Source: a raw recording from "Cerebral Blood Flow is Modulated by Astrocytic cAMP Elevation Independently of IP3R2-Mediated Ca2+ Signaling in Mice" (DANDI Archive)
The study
Astrocytes wrap the brain's blood vessels. The authors ask whether raising astrocyte cAMP changes vessel diameter, and whether that needs calcium release through the IP3 receptor type 2 (IP3R2). bPAC, a bacterial enzyme that makes cAMP under blue light, was expressed in mouse cortical astrocytes by AAV.

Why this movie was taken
It is one of many recordings made to compare cAMP signals in IP3R2 wild-type and knockout mice; nobody picked it for what it shows. This is a wild-type female, 15 weeks, awake, somatosensory cortex seen from above with a one-photon macroscope. Astrocytes carry Pink Flamindo, which brightens as cAMP rises; vessels are dark and single cells are not resolved. Left: fluorescence. Right: smoothed change from the first 18 s (mid-grey none, white brighter, black dimmer; -16.1% to +16.1%). Blue light is on from 18.9 to 19.9 s; the even flash then is light leaking into the camera. The clip runs 0 to 119.2 s, 150 frames about 0.8 s apart, each averaging 4 raw frames, excerpted from a longer recording. Scale not recorded. Blood volume, movement and bleaching also change brightness; motion and bleaching were not corrected.

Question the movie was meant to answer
Does the astrocyte cAMP signal change after a blue-light pulse, and if so when, where and for how long?

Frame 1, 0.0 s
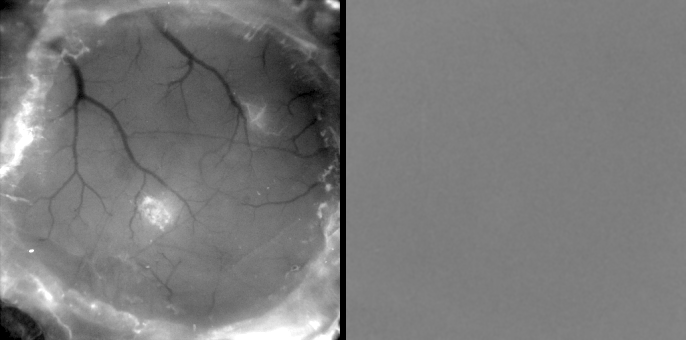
Astrocytes in the somatosensory cortex of this awake mouse form a near-continuous network beneath the pial surface, and their endfeet wrap the vessels that enter the tissue. They normally make cAMP when transmitters such as noradrenaline or adenosine activate Gs-coupled receptors and adenylyl cyclase, and phosphodiesterases break it down. Here bPAC will bypass those receptors, making cAMP directly from ATP during a one-second light pulse, while Pink Flamindo reports the balance between synthesis and breakdown. In the wider study, the question is whether this cAMP alters vessel diameter, and whether that needs IP3R2, the calcium release channel that is intact in this animal.

The tissue is now at its pre-stimulus baseline. Branching surface vessels stand out dark because blood absorbs light and carries no sensor, while the parenchyma between them gives a diffuse glow pooled from many astrocytes. A speckled bright patch beside a vessel branch could be dense expression, perhaps near an injection site, or autofluorescent damaged tissue; its brightness alone does not mean high cAMP. The change map is almost uniformly neutral, so no region departs clearly from its own early average. That shows a steady signal, but not how much cAMP the resting cells contain.

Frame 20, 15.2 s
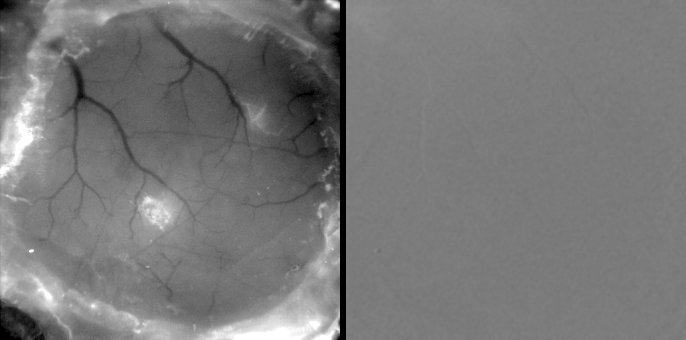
Astrocyte cAMP shows no sustained change across the cortex before the light pulse, so synthesis and breakdown appear roughly balanced at this scale. Pink Flamindo stays within a small, field-wide flicker, slightly brighter near 4.8 s and back to neutral by 8 s, with no region pulling away. Because these frames are part of the reference average, slow drift would be partly hidden, and brief signals in single astrocytes would be lost in the pooled glow.

The larger surface vessels leave faint traces in the change map that come and go and reverse between brighter and darker. In an awake animal, this probably reflects small brain movements, possibly with fluctuations in vessel diameter or blood volume, rather than cAMP in the endfeet. A response to bPAC will therefore need to exceed this flicker, persist, and extend into the parenchyma between vessels.

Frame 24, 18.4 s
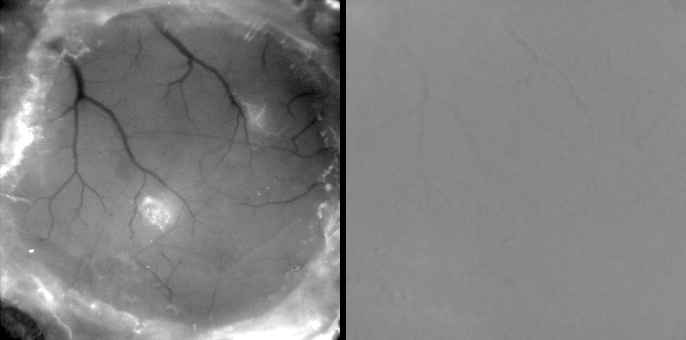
Astrocyte cAMP remains at its pre-stimulus balance as the blue pulse approaches, with no patch of parenchyma departing from its neighbours. The pooled Pink Flamindo signal is slightly brighter across the whole field at 18.4 s, but it rose about as much at 16.8 s and was closer to neutral at 17.6 s, so this is still flicker rather than early bPAC activity.

The two large surface vessel trees turn faintly brighter than their baseline by 16.8 s, nearly vanish at 17.6 s, and are faintly darker at 18.4 s. Because both trees reverse together within about two seconds, the cause is probably shared: slight brain movement toward or away from focus, or a change in blood volume and so in light absorption. Endfoot cAMP would be expected to change more slowly and spread beyond the vessel outlines. No change in vessel diameter can be read from these traces.

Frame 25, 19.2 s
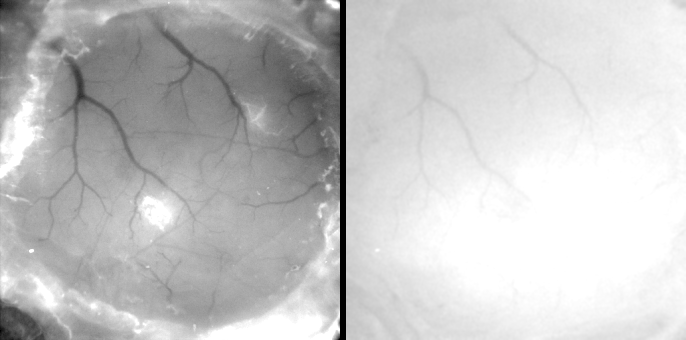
Astrocytes carrying bPAC are now under blue light, so the enzyme has probably begun turning ATP into cAMP, but this frame cannot show it. The whole field brightens within one frame, exceeding the map's upper limit across a broad patch of parenchyma around and beyond the ends of the vessel branches. So abrupt a jump, spanning even the tissue at the window's edge, fits blue light reaching the camera. Any Pink Flamindo rise is hidden beneath it, since cAMP must first accumulate and bind the sensor.

The flash is not perfectly even. The saturated patch probably marks where the blue light is strongest, though blue-excited fluorescence could add to it, so it need not be where cAMP is highest. Vessels gain less than the tissue around them, probably because haemoglobin absorbs blue light strongly; this is not evidence of constriction or dilation. Only brightness that outlasts the pulse can count as a cAMP response.

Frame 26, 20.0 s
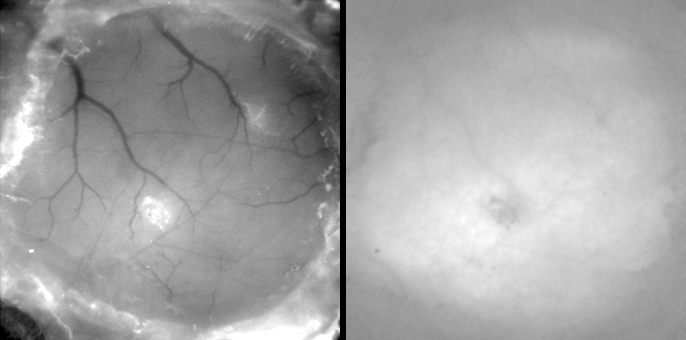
Astrocytes have probably begun to accumulate cAMP: with the blue pulse just over, Pink Flamindo stands about 10% above baseline on average across the exposed cortex. The rise follows the tissue, ending fairly sharply at parts of the window margin, and is strongest around the speckled patch and toward the nearby vessel branches, not simply where the flash saturated. The vessel trees leave only faint darker traces. Such a broad, near-simultaneous rise fits bPAC making cAMP in many astrocytes at once rather than a wave spreading between cells.

The tissue outside the window is also 2 to 3% brighter, so averaging may have caught the end of the flash. Some red sensors built on the same fluorescent protein brighten under blue light alone, but recover with half-lives below a second [PMC3586699], and cultured cells with Pink Flamindo alone changed little [PMC5544736]; persistence must still decide.

The speckled patch brightens by a smaller percentage than its surroundings, about 10% against 13%, and so, slightly, does a smaller bright patch near the end of the farther vessel tree. The speckled patch starts brighter, so its absolute gain is close to its neighbours'. That fits steady extra light, such as autofluorescence, added to responding tissue better than an absent response. No vessel diameter change is evident.

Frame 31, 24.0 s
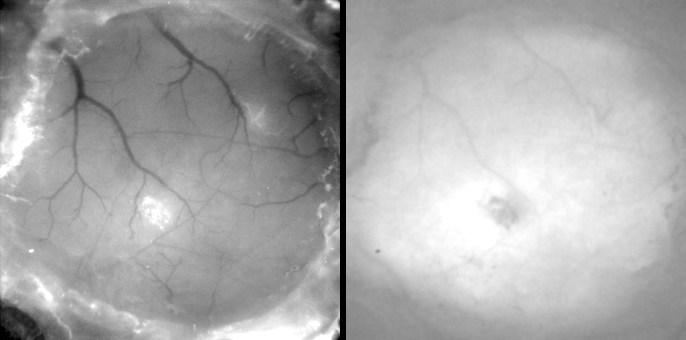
Astrocytes keep a raised cAMP after the blue light has gone: Pink Flamindo stays bright across the exposed cortex and climbs from about 10% to 12% above baseline over these four seconds, reaching the map's upper limit beside the speckled patch by 24.0 s. Leaked light ended with the pulse, and a brief blue-induced brightening of the sensor should fade rather than grow, so a real cAMP rise is now the better reading. In other work, currents driven by bPAC's cAMP outlast a brief flash by tens of seconds [PMC6218482], so the enzyme may still be outpacing phosphodiesterases; the purified sensor also takes up to about 5 s to reach its peak [PMC5544736], so lag in the sensor may add to the climb.

More than half of the climb comes in one step at 24.0 s, and parts of the tissue outside the window brighten with it, so some of that step is probably shared flicker. The smaller rise up to 23.2 s, while tissue outside the window dims, is the safer evidence.

The rise deepens in place, without a travelling front, which fits many astrocytes making their own cAMP. The stronger region could reflect more enzyme, sensor or light.

The vessel trees stand out because they gain less than the parenchyma, as expected for blood without sensor. Their contrast peaks at 23.2 s and then weakens, so blood-volume or focus changes probably contribute; dilation or constriction cannot be read.

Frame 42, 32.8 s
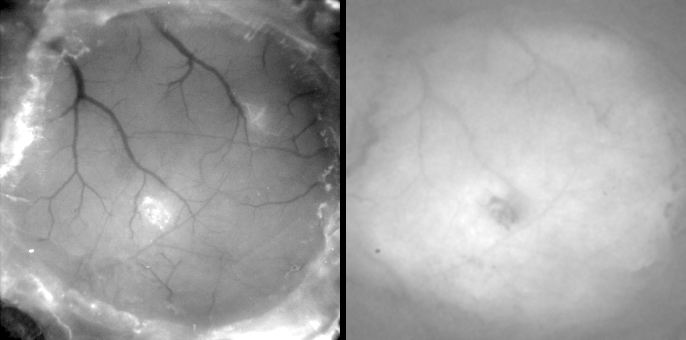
Astrocyte cAMP has probably passed a broad crest: Pink Flamindo reached about 12% above baseline between roughly 25 and 30 s, and about 13 s after the pulse it is still near 10%, strongest around the speckled patch. Such persistence further supports a real cAMP rise, with bPAC synthesis perhaps roughly matched by phosphodiesterase breakdown at the crest. The clipped map hides the highest values beside the patch, though the fluorescence itself is not saturated in the parenchyma and stands about 16% up there.

The signal does not hold steady. It dips by just under 2 points at 27.2 s, recovers by 28.8 to 29.6 s, and is almost 3 points lower at 32.8 s. This last drop is clearly larger than the reversible dip and may include the first decline, but tissue outside the window dims by 1 to 2 points too, so part of it is shared flicker.

The vessel trees fade when the field is bright and darken at both dips. That coupling suggests blood absorption or a focus shift acting on top of the cAMP signal; it does not establish dilation. The elevated area keeps its shape, with no spreading front.

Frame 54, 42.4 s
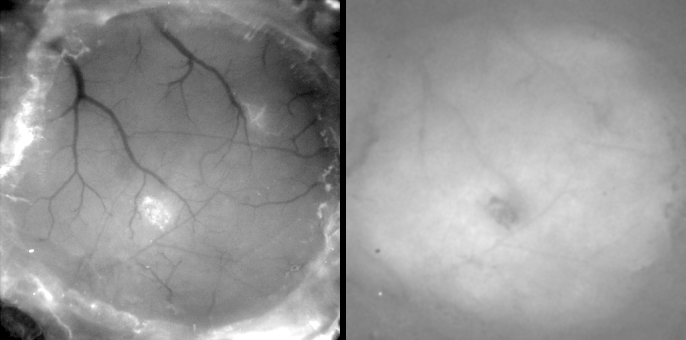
Astrocyte cAMP is probably in slow decline, with phosphodiesterase breakdown outpacing synthesis. Pink Flamindo recovers at 34.4 to 36.0 s only to about 10.5%, short of the 12% reached before, so the drop at 32.8 s was partly flicker and partly the start of the fall. It then steps down at 36.8 s and stays lower through 42.4 s, at about 7.4%, still well above baseline across the exposed cortex. In other work, currents driven by bPAC's cAMP decayed with a time constant of about half a minute after a brief flash, and the cAMP itself fell more slowly [PMC6218482], which would fit this timing.

Part of the fall is not cAMP: tissue outside the window also dims by 1 to 2 points, so bleaching or shared flicker contributes. Within the cortex, the parenchyma around the upstream trunks of the vessel trees loses most, falling to about half its elevation since 35 s, while tissue beside the speckled patch stays strongest. Local blood absorption or weaker bPAC activation could explain that difference.

The vessel traces nearly vanish at 34.4 to 35.2 s, darken again by 40.8 s and soften by 42.4 s without matching recovery in the parenchyma, so the decline is not simply the vessel-linked fluctuation. No clear change in vessel diameter appears.

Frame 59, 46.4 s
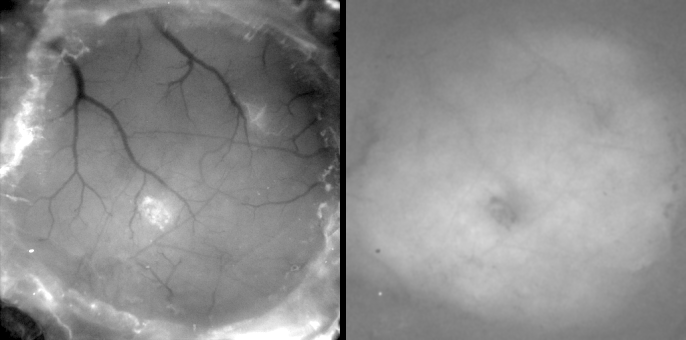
Astrocyte cAMP probably continues to fall slowly as phosphodiesterases clear it faster than the waning bPAC makes it. Pink Flamindo brightens slightly at 43.2 s, then drifts down to its lowest level of this interval at 46.4 s, about 5.6% above baseline on average, some 26 s after the pulse. The decline is therefore much slower than the rise.

Every region loses a similar amount, about 1.5 to 2 points, slightly more beside the speckled patch and slightly less toward the far window margin. Because the tissue around the upstream vessel trunks had least to lose, it is left with only about 2%, while the parenchyma around the patch stays brightest. With no moving boundary, this looks like fading in place from unequal starting levels; weaker bPAC activation upstream or more blood absorption could each explain the difference. Tissue outside the window also darkens by up to about a point, so bleaching or shared drift accounts for part of the loss.

The vessel traces sharpen at 44.0 s and soften again by 46.4 s while the parenchyma dims further. This again separates the slow decline from the faster vessel-linked fluctuation, but does not show a diameter change.

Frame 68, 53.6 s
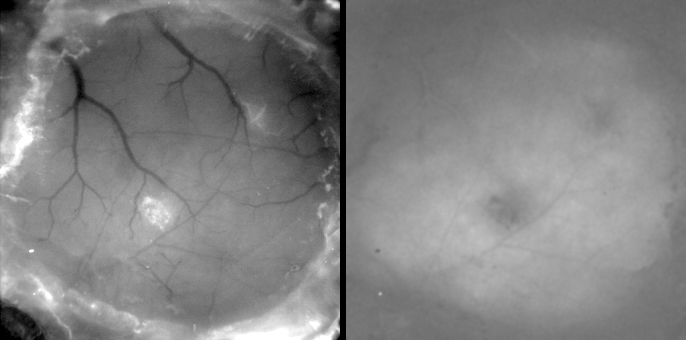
Astrocyte cAMP probably continues its slow fall as phosphodiesterases outpace the waning bPAC, yet Pink Flamindo stays above baseline across much of the cortex about 34 s after the pulse. The signal rebounds to about 7% at 48.0 s and holds near 6% until 52.0 s, then drops to 3% by 53.6 s. That drop is too fast to be all cAMP: tissue outside the window dims in the same two steps, by 1 to 4 points, so a focus or blood-volume change, or movement, probably makes much of it. Over the interval the tissue beside the speckled patch loses most, and the tissue around the upstream trunks reaches its own baseline.

Both vessel trees reverse from darker to brighter at 47.2 to 48.0 s. At 51.2 to 52.0 s the cortex sits slightly to one side and returns by 53.6 s, and the vessels of the nearer tree show paired bright and dark edges; sideways movement therefore explains the opposite signs within the tree. By 53.6 s, thin vessels passing beside the speckled patch darken, as does tissue at its edge, while the large trunks stay faintly bright. More blood in these vessels, possibly venules, would fit, but so would a focus shift. Neither shows that cAMP changed vessel diameter.

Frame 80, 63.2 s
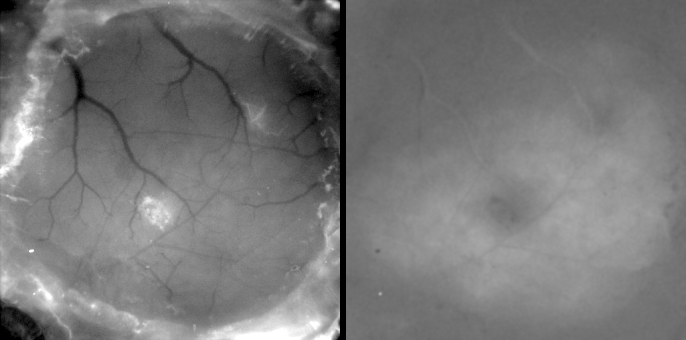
Astrocyte cAMP probably keeps falling as phosphodiesterases outpace the waning bPAC, but some cells still hold a raised level about 43 s after the pulse. Pink Flamindo changes little from 54.4 to 62.4 s, easing from about 3.4 to 2.6% above baseline, then steps down to under 1% at 63.2 s. Tissue outside the window drops at the same moment, so that step is mostly shared rather than sudden cAMP loss. The clear elevation shrinks toward the parenchyma around the speckled patch and downstream branches, while the tissue around the upstream trunks now sits about 3% below its baseline. Weaker activation there would have left less signal to lose, so this retreat need not be a travelling process.

Tissue outside the window is also about 2 to 4% below baseline, so bleaching or shared drift, rather than cAMP falling below rest, probably explains the undershoot. That loss would make the remaining cAMP signal look smaller than it is.

Both vessel trees turn brighter than their surroundings by 60.8 to 61.6 s, as the cortex shifts slightly sideways, and remain faintly so at 63.2 s. Less blood would fit, but so would that movement or a focus shift. At 55.2 s the trunk of the nearer tree has two darker edges and a lighter core without any measurable shift of the field, so a small local widening or blurring of that trunk is possible.

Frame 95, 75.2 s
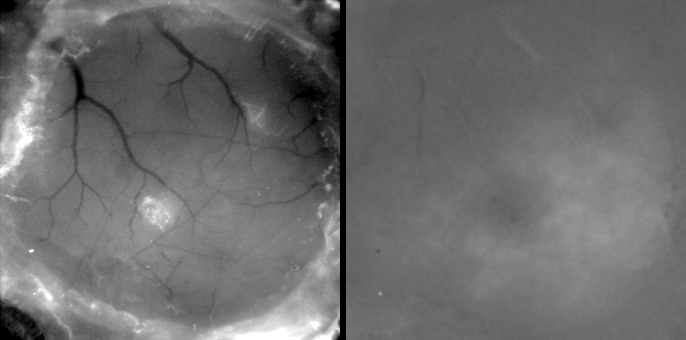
Astrocyte cAMP probably keeps falling as phosphodiesterases clear it faster than the waning bPAC replaces it, yet a raised patch survives about 55 s after the pulse. After little change or a slight rebound at 65.6 s, Pink Flamindo fades gradually, most around the terminal branches of the vessel tree beside the speckled patch, which lose over 4 points against 2 in the surviving patch. The remaining elevation lies mainly between the speckled patch and the window margin, beyond the ends of the other tree, and stands about 5 points above the tissue around the upstream trunks. It lies where the flash was among the strongest relative to resting brightness, so these cells may have received more light and made more cAMP; slower clearance is also possible. Tissue outside the window stays below baseline, so bleaching or drift still exaggerates the loss.

The speckled patch and a rim of tissue around it now sit below baseline, as expected if steady autofluorescence dilutes the signal there.

One branch of the nearer tree darkens at 65.6 s, partly reverses by 71.2 to 74.4 s and is darker again at 75.2 s, while the other tree becomes brighter. At 69.6 s the cortex shifts slightly sideways and the nearer tree shows paired bright and dark edges. The same branch had already darkened against the other tree at 4.8 s, before any blue light, so its opposite sign is not a sign of cAMP.

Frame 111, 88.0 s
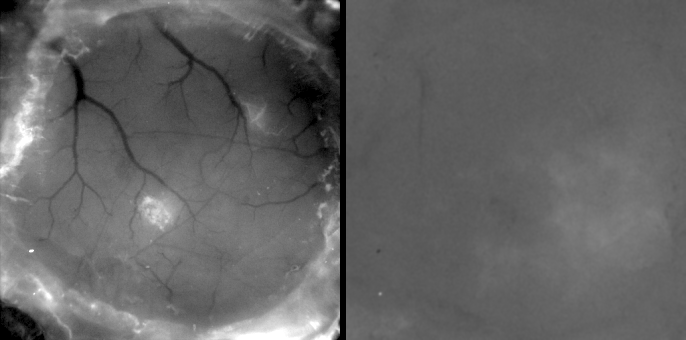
Astrocyte cAMP has probably returned close to rest over most of the cortex about 68 s after the pulse, as phosphodiesterases clear what the waning bPAC no longer replaces. Pink Flamindo changes little until 79.2 s, then declines to its lowest level of this interval at 88.0 s. The remaining patch, between the speckled spot and the window margin, is now near its own baseline and stands out mainly because its surroundings are lower. Tissue outside the window dims too, so bleaching or drift still hides part of any residual cAMP signal, and its true endpoint cannot be read.

The speckled spot stands out less as the tissue around it fades, which fits a poorly responsive spot rather than one losing cAMP.

The vessel trees turn faintly brighter at 81.6 s, soften, and the one farther from the spot brightens again at 85.6 s, while one branch of the nearer tree is dark again by 88.0 s. These reversals fit movement or blood-volume fluctuation, not a sustained diameter change.

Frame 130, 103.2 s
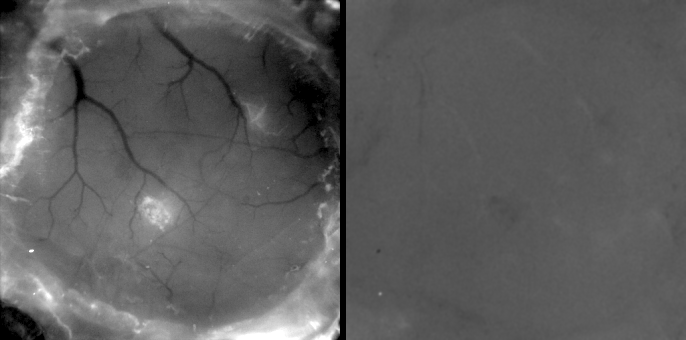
Astrocyte cAMP has probably returned close to rest in the last responding patch too, about 83 s after the pulse, as phosphodiesterases remove what remains. Measured against the parenchyma around the upstream trunks, Pink Flamindo in the patch falls steadily, from 3 points of excess at 88.0 s to about 1.4 at 92.8 s, 1 at 98.4 s and little more than half a point by 103.2 s. The abrupt dimming at 93.6 to 95.2 s is shared by the whole field, including tissue outside the window, and is partly reversed by 96.8 s, so it is not a sudden loss of cAMP. The patch breaks up in place into faint remnants, with no moving boundary, which fits cells clearing their own cAMP at slightly different rates. Because the whole field now sits about 5% below baseline, bleaching or drift could still hide a small, uniform residue.

The speckled spot stays slightly darker than its neighbours after their response has gone, so dilution by steady light cannot be the whole cause; faster bleaching or a focus shift probably adds to it.

Both vessel trees brighten at 90.4 s, darken at 94.4 s and nearly match their surroundings by 100.8 s, again fitting movement or blood-volume fluctuation. The dark band of the nearer tree's trunk has meanwhile broadened by roughly a tenth since the start, becoming shallower, while its branches have not kept pace. A local focus change could do this as easily as dilation.

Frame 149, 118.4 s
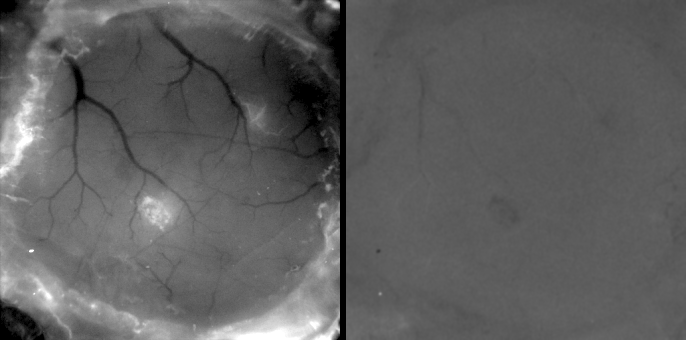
Astrocyte cAMP has probably settled near rest across the exposed cortex, with phosphodiesterases again balancing synthesis. Pink Flamindo stops declining: the parenchyma remains almost uniform, 4 to 5.5% below baseline, from 103.2 to 118.4 s, with only shared flicker that includes a brief brightening at 113.6 s. The last responding patch becomes indistinguishable from the tissue around the upstream trunks by about 106 to 108 s and does not return. Tissue outside the window levels off at a similar depth, so earlier bleaching or drift still prevents an exact reading of the endpoint.

Both vessel trees brighten at 110.4 to 113.6 s while the cortex is shifted slightly sideways; at 115.2 s the nearer tree abruptly turns darker than its surroundings, and it is still faintly dark at 118.4 s. So fast a reversal again fits movement or blood-volume fluctuation. A faint glow in the parenchyma beyond the fine branches of the nearer tree, clearest at 113.6 s, fades with the bright vessels and is too weak to call a new cAMP signal.

Overall, the pulse is followed by one broad, probable cAMP rise that builds within seconds, crests until about 30 s and fades unevenly by about 105 s. This single wild-type recording cannot show whether IP3R2 matters. Of the vessels, only the nearer trunk's dark band ends clearly broader, and blurring could explain that.

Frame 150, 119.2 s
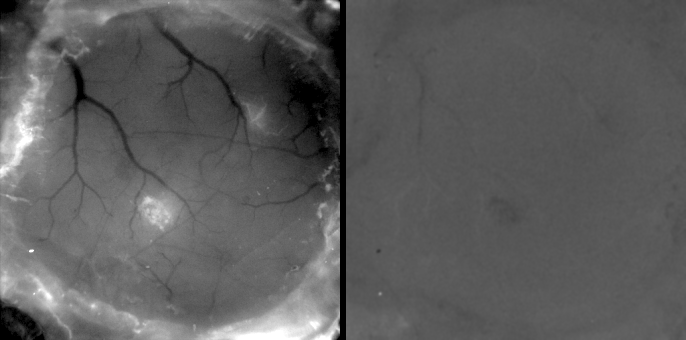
Astrocyte cAMP shows no new change in this last 0.8 s, which fits synthesis and breakdown having returned to near balance about 99 s after the pulse. Pink Flamindo dims very slightly and evenly, inside and outside the window, a step no larger than the flicker seen before stimulation. No patch of parenchyma rises again, including the one that responded longest.

The fine end branches of the tree beside the speckled spot turn faintly brighter than the tissue around them, while part of the trunk feeding them stays faintly darker. Opposite signs within one tree fit small movement or local blood-volume fluctuation better than cAMP in the endfeet, and they do not show a diameter change. The speckled spot remains below its surroundings, as expected if it bleached faster or shifted in focus.

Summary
Cortical astrocytes balance cAMP synthesis against breakdown by phosphodiesterases; bPAC adds light-driven synthesis without receptor activation. Before the pulse, Pink Flamindo showed only field-wide flicker of about 1%. The flash at 19.2 s hid any response. By 20.0 s the sensor was about 10% above baseline across most of the exposed cortex, and it rose to about 12% between 25 and 30 s, after the light had ended, which favours real cAMP accumulation over leaked light. It then declined, with reversible dips and some shared downward steps, much more slowly than it had risen, probably as bPAC activity waned and phosphodiesterases caught up. Corrected for dimming of tissue outside the window, the average elevation halved by about 60 s. Parenchyma around the upstream vessel trunks lost its elevation between about 54 and 63 s, while a patch between the speckled spot and the window margin kept a shrinking excess until roughly 100 s. No travelling front appeared. By 106 to 119 s the cortex was nearly uniform, 4 to 5.5% below baseline, with tissue outside the window at a similar depth, so bleaching or drift contributed.

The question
Largely answered. Astrocyte cAMP very probably rose after the pulse: Pink Flamindo brightened by 20.0 s across nearly the whole exposed cortex, most strongly around the speckled patch (about 16% at its crest, about 8% around the upstream trunks). It crested until about 30 s, was clearly raised at 46.4 s, was confined largely to one region at 75.2 s, and was gone as a regional difference by about 106 s. Onset within the flash and exact return to rest cannot be read. There is no recording of sensor without bPAC here; blue light alone changed Pink Flamindo little in cultured cells [PMC5544736], and a related sensor's blue-light artefact decayed with a half-life under a second [PMC3586699], so an artefact is unlikely to explain a signal lasting over a minute. Two IP3R2 knockout recordings from the same dataset also show a prompt rise that fades over about a minute or more, so the channel does not seem necessary for the cAMP signal itself; two animals cannot show whether its size or timing differs. Any effect on vessel diameter remains unsettled.

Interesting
First, the longest-lasting response does not match the strongest early one. Tissue on the speckled spot's other side was the brightest early but had faded below the lasting patch by about 64 s. Clipping does not cause this, because the fluorescence itself shows it, and a second recording of the same mouse repeats the pattern almost exactly. The lasting patch lies where the flash was among the strongest relative to resting brightness, so stronger bPAC activation is possible, as are slower clearance or unequal sensor and enzyme expression. Confidence: high in the difference, low in the cause. Test: even illumination, weaker pulses, phosphodiesterase inhibition, and maps of bPAC and sensor.

Second, the speckled spot, and more weakly a smaller bright patch near the end of the farther tree, brightened by a smaller percentage than their surroundings and ended slightly below them. The speckled spot's absolute gain was close to its neighbours', so steady autofluorescence from injured tissue or debris lying over responding tissue is plausible. Confidence: high in the difference, low in the cause. Test: two-photon imaging, then GFAP staining and histology.

Third, the dark band of the nearer tree's trunk broadened slowly by about 12% and grew shallower, while its branches and the farther tree changed by no more than about 5%; the repeat recording shows no such broadening. Slow dilation of that segment is possible, but local blurring is at least as likely. The branch darkening at 65.6 s is weaker evidence, since that branch also darkened at 4.8 s, before the light, and some paired edges coincide with small sideways movement. Confidence: low. Test: image registration, labelled plasma, direct diameter measurement and controls without bPAC.

